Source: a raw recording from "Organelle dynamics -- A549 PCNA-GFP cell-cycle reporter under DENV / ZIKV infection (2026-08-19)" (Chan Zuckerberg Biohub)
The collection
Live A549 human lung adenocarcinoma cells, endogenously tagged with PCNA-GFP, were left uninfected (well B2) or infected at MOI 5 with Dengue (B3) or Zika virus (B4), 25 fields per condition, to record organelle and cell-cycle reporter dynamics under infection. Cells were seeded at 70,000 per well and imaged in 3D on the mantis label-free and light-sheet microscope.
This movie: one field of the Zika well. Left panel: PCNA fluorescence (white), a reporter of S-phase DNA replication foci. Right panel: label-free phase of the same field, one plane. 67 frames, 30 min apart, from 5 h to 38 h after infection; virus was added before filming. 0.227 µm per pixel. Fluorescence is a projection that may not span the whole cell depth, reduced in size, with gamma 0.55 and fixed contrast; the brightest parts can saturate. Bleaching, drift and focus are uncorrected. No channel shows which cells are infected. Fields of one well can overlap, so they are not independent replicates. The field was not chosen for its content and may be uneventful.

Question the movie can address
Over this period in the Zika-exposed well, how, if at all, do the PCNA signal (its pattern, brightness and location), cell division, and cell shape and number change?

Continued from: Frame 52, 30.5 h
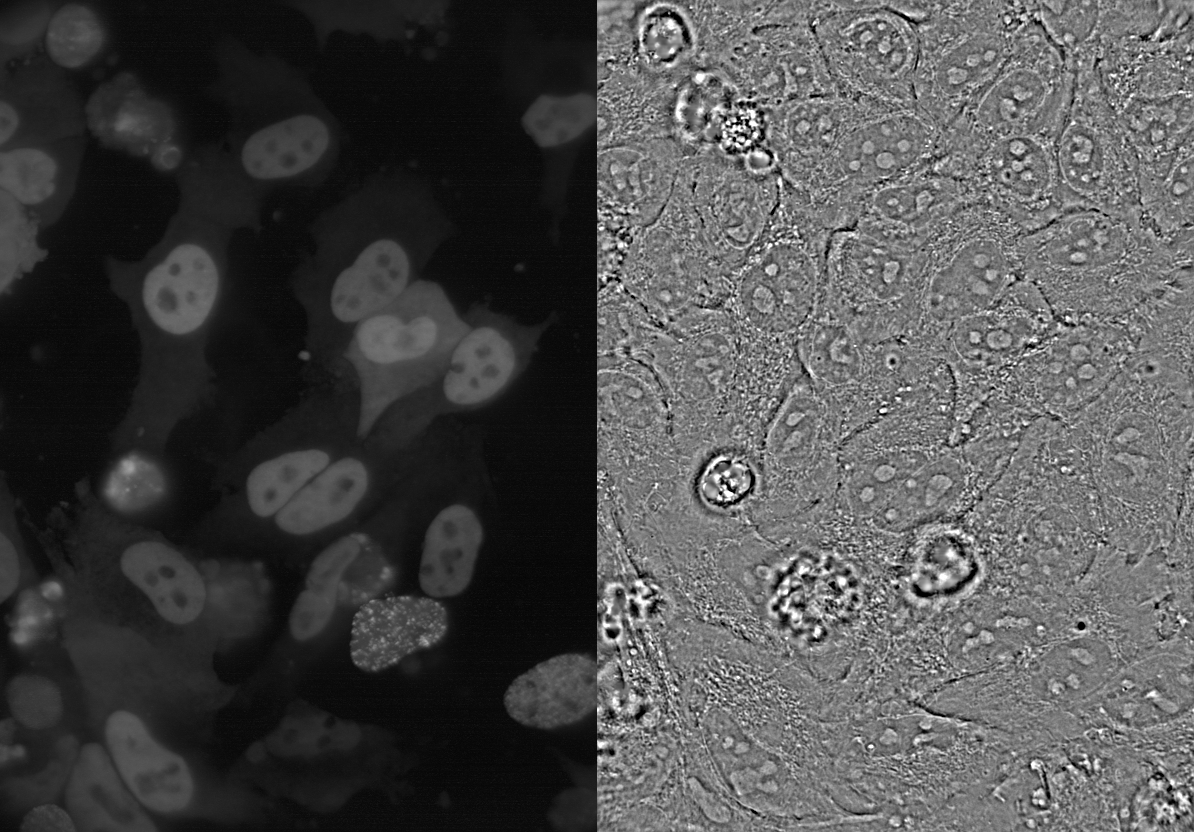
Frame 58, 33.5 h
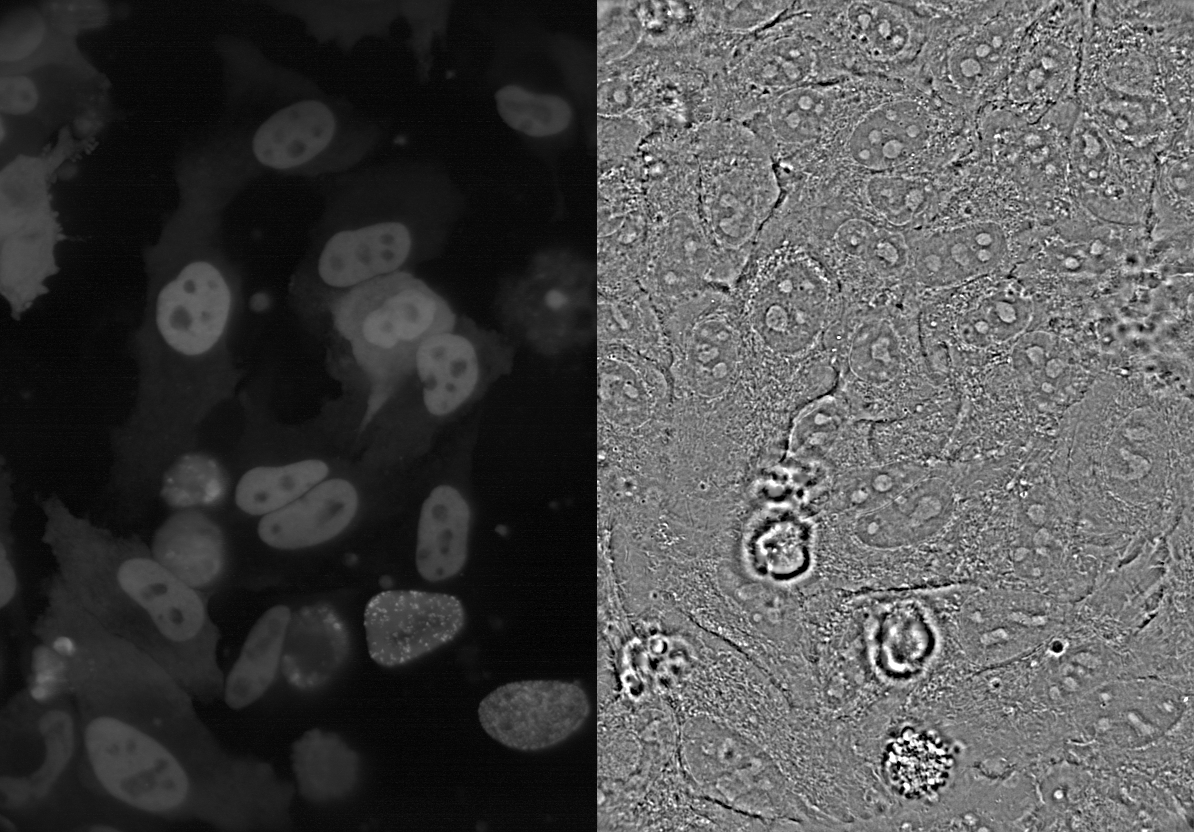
Cells are still dying while replication goes on and no new mitosis is evident. A cell at the lower centre with a patchy, dim nucleus is still spread at 32.5 h. By 33 h it has contracted into a granular ball with diffuse PCNA and no distinct nucleus, so it is very probably dying. It is another daughter of the three-way mitosis at 8 h, so two of those three daughters are now lost, at 29.5 and 33 h.

A blurred granular body with faint PCNA and one brighter spot drifts in at the right edge at 33 h and moves some 15 µm by 33.5 h. Intact nuclei lie below it, so it is more likely a dead cell floating above the layer than a new death.

The cell that died at 29.5 h condenses into a phase-bright sphere by 31.5 h, then shifts beside an older corpse. The upper-left remains lose most of their PCNA signal, probably by degradation or detachment. Both sisters of the 20 h division still survive.

The lower-right nucleus keeps bright, scattered foci 17 h after S-phase entry and has not cleared them as the earlier late-S nuclei did. This strengthens the case for slowed or stalled replication, though persistent repair foci could look alike. The other S-phase nucleus remains speckled after about 8.5 h, which is less unusual. Smooth nuclei stay smooth.

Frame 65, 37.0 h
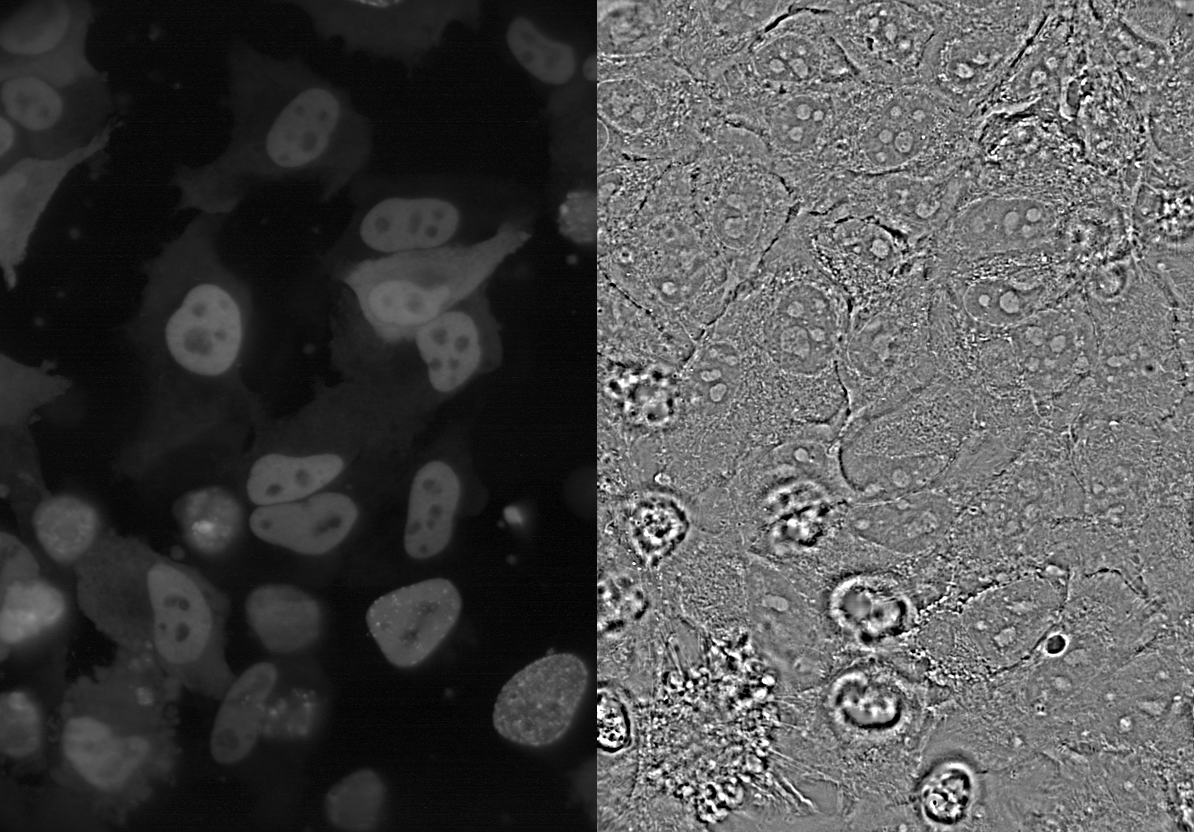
Replication was slowed in the lower-right nucleus, but it was not permanently stalled. Its scattered foci thin out from about 34.5 h, leaving only a few at the rim and near the nucleoli at 37 h while PCNA spreads smoothly through the nucleoplasm. It is therefore probably finishing S phase some 20 h after entry. This unloading takes hours, against 30 to 60 minutes for bulk clearance in most earlier nuclei. The neighbouring S-phase nucleus remains speckled 12 h in.

Death continues. The lower-left-edge cell with a horseshoe-shaped nucleus becomes granular by 34.5–35 h and is then replaced by rounded remains, and a PCNA-dark cell at the left edge breaks into blebs by 34.5 h. The large cell beside the first keeps a smooth, oval nucleus until 36.5 h. By 37 h it is contracting and blebbing, with a shrunken, irregular nucleus, so it is probably entering apoptosis. This nucleus ended bulk replication at 15 h and lost its last foci by about 21 h, yet never divided in the 16 to 21 h since; earlier cells here took 2 to 4 h from S phase to mitosis. A prolonged G2, such as a damage checkpoint imposes, or withdrawal from the cycle could explain this.

No PCNA-positive cell clearly divides. A PCNA-dark cell at the upper right blebs at 36.5 h and could be dividing or dying.

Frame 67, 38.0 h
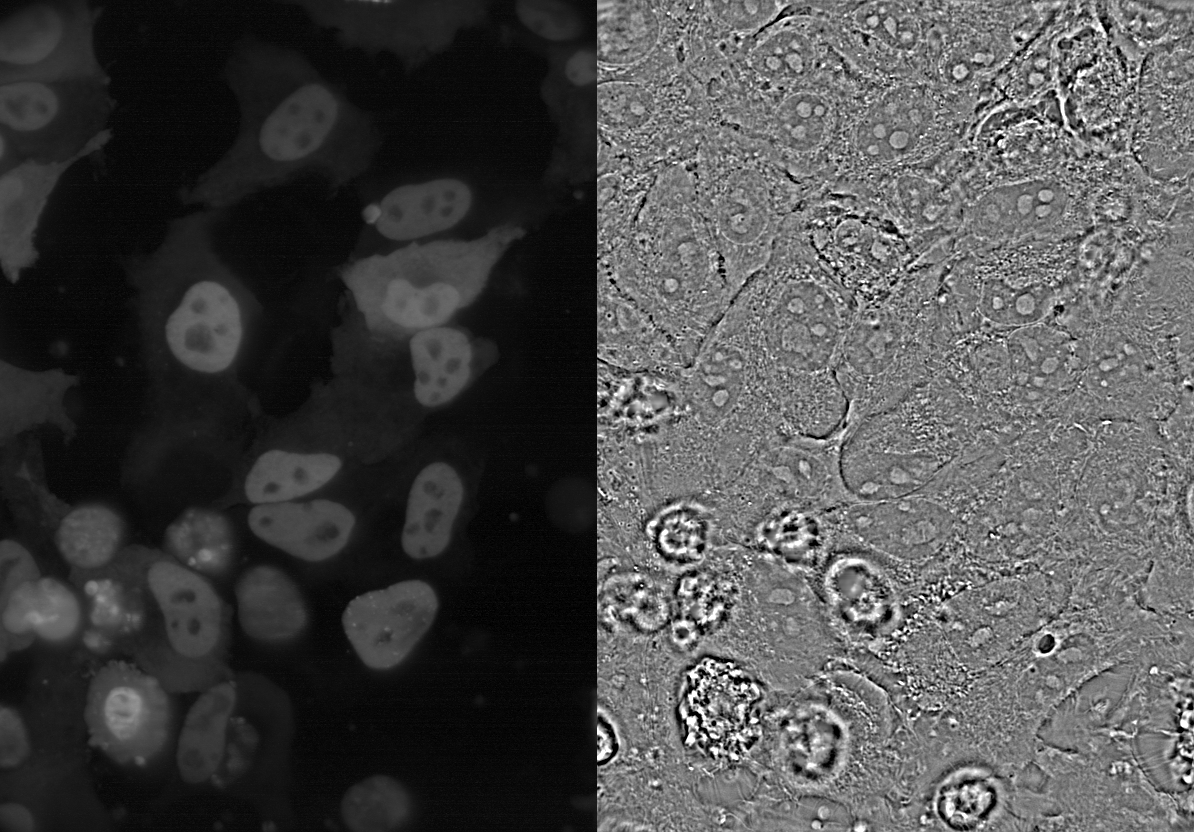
Death is still removing cells as the movie ends. The large lower-left cell, already blebbing at 37 h, rounds up by 37.5 h, and by 38 h PCNA is concentrated in a small, bright, still-bounded nucleus inside a granular ball. In the mitoses here PCNA spread through the cell, so this supports apoptotic condensation after its long G2-like pause. The speckled S-phase nucleus at the right edge, intact at 37.5 h, is gone from view at 38 h; phase shows an emptied footprint with retraction fibres and granular material at the field edge. That cell has retracted and is probably dying, about 13 h into S phase.

The slow lower-right nucleus keeps only a few faint foci, so it is close to finishing replication.

The surviving PCNA-positive nuclei are mostly smooth, with no new S-phase entry or mitosis. Both sisters of the upper pair that looked newly born at 5 h have stayed smooth for all 33 h, so some cells never visibly entered S phase here.

Across the movie, early cycling gives way to less division and more death. Uninfected fields imaged in the same way still show replicating nuclei and rounded mitoses at 36–38 h and little granular debris. That argues against imaging or the reporter alone and is compatible with Zika damage, but one well per condition and different starting density leave the cause open.

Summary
A549 cells copy their DNA with PCNA clamped onto replication sites, release it in G2, disperse it at mitotic envelope breakdown and re-import it into daughter nuclei. At 5 h, about half of the PCNA-visible nuclei were replicating. Until about 17 h, several nuclei moved from fine to large late foci and cleared most of them within 30–60 minutes. One S phase took about 11 h, and G2 lasted 2–4 h in five cells. Cells divided repeatedly until about 20 h, but some exits were abnormal: one mitosis at 8 h split three ways, and others left lasting lobed nuclei.

The first clear death came at 12–12.5 h, in a probably binucleate replicating cell. A second followed at 21 h, and from about 24 h deaths became frequent, mostly by blebbing, nuclear breakup and PCNA-filled fragments, which suggests apoptosis. Many corpses stayed in the layer. Replication became rare, one nucleus took about 20 h to near completion, and another, finished by 15–21 h, never divided before dying at 37–38 h. By 38 h the surviving PCNA-positive nuclei were mostly smooth, but many flat cells remained attached.

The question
The movie answers the descriptive question partly. PCNA shifts from common replication foci (5–10 h) to mostly smooth nuclei (38 h). Its large local changes follow S phase, mitosis and death; slow brightness trends are unreliable because bleaching and focus are uncorrected. Clear PCNA-positive divisions run from 6 to 20 h, with a probable one at 27.5 h, when PCNA-dark cells were also dividing. Rounded, granular cells accumulate from 24 h, so viable cells are lost locally, but migration and PCNA-dark cells prevent a net count. Smooth PCNA cannot separate G1, G2 and quiescence.

Roughened phase texture, a proxy for dying cells and debris, rises from about 0.7% of this field (5–10 h) to over 4% (33.5–38 h). A second Zika field went from 2% to 8%, while three uninfected fields stayed below 1%. Two of these still showed replication and mitosis at 36–38 h. This fits a virus effect but does not prove it: infection is unmarked, each condition is one well, and the uninfected fields began sparser.

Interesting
1. Daughters whose nuclei stayed misshapen after mitosis tended to die. Both from the abnormal pair seen at 5 h (at 21 and 26.5 h), both from the 15.5 h division (27.5 and 30 h) and two of three from the three-way mitosis (29.5 and 33 h) were lost. Both daughters of the 7, 13.5, 19 and 20 h divisions survived to 38 h, including nuclei that had been cleft or dumbbell-shaped but filled out. Missegregation could explain this. Zika causes multilobed nuclei in neural progenitors, but far less in the other lines tested [PMC9093132], and lobed nuclei also appear in uninfected fields here. Confidence is moderate for the association and low for the cause. A histone marker, viral reporter and caspase sensor in matched wells would test it.

2. Cycle progress became uneven. One S phase lasted about 20 h (16.5 to beyond 36 h), with foci dispersing over hours; its probable sister entered S phase some 9 h later and was probably lost at 38 h. Another cell stayed undivided for 16 h or more after S phase. Replication stress, a damage checkpoint or nucleotide shortage could be responsible. The delays are fairly certain, but they are single cells. EdU pulses, γH2AX and viral-antigen staining could separate these.

3. Nucleoli look irregular and lobed at 5–10 h but smoother and rounder at 38 h. Zika capsid can enter and disrupt nucleoli in neural cells [PMC5709411], but one uninfected field showed a similar rounding, so crowding or cell-cycle stage may suffice. Confidence in a viral link is low. Blind shape scoring in more fields, with nascent-rRNA labelling and capsid staining, would test it.

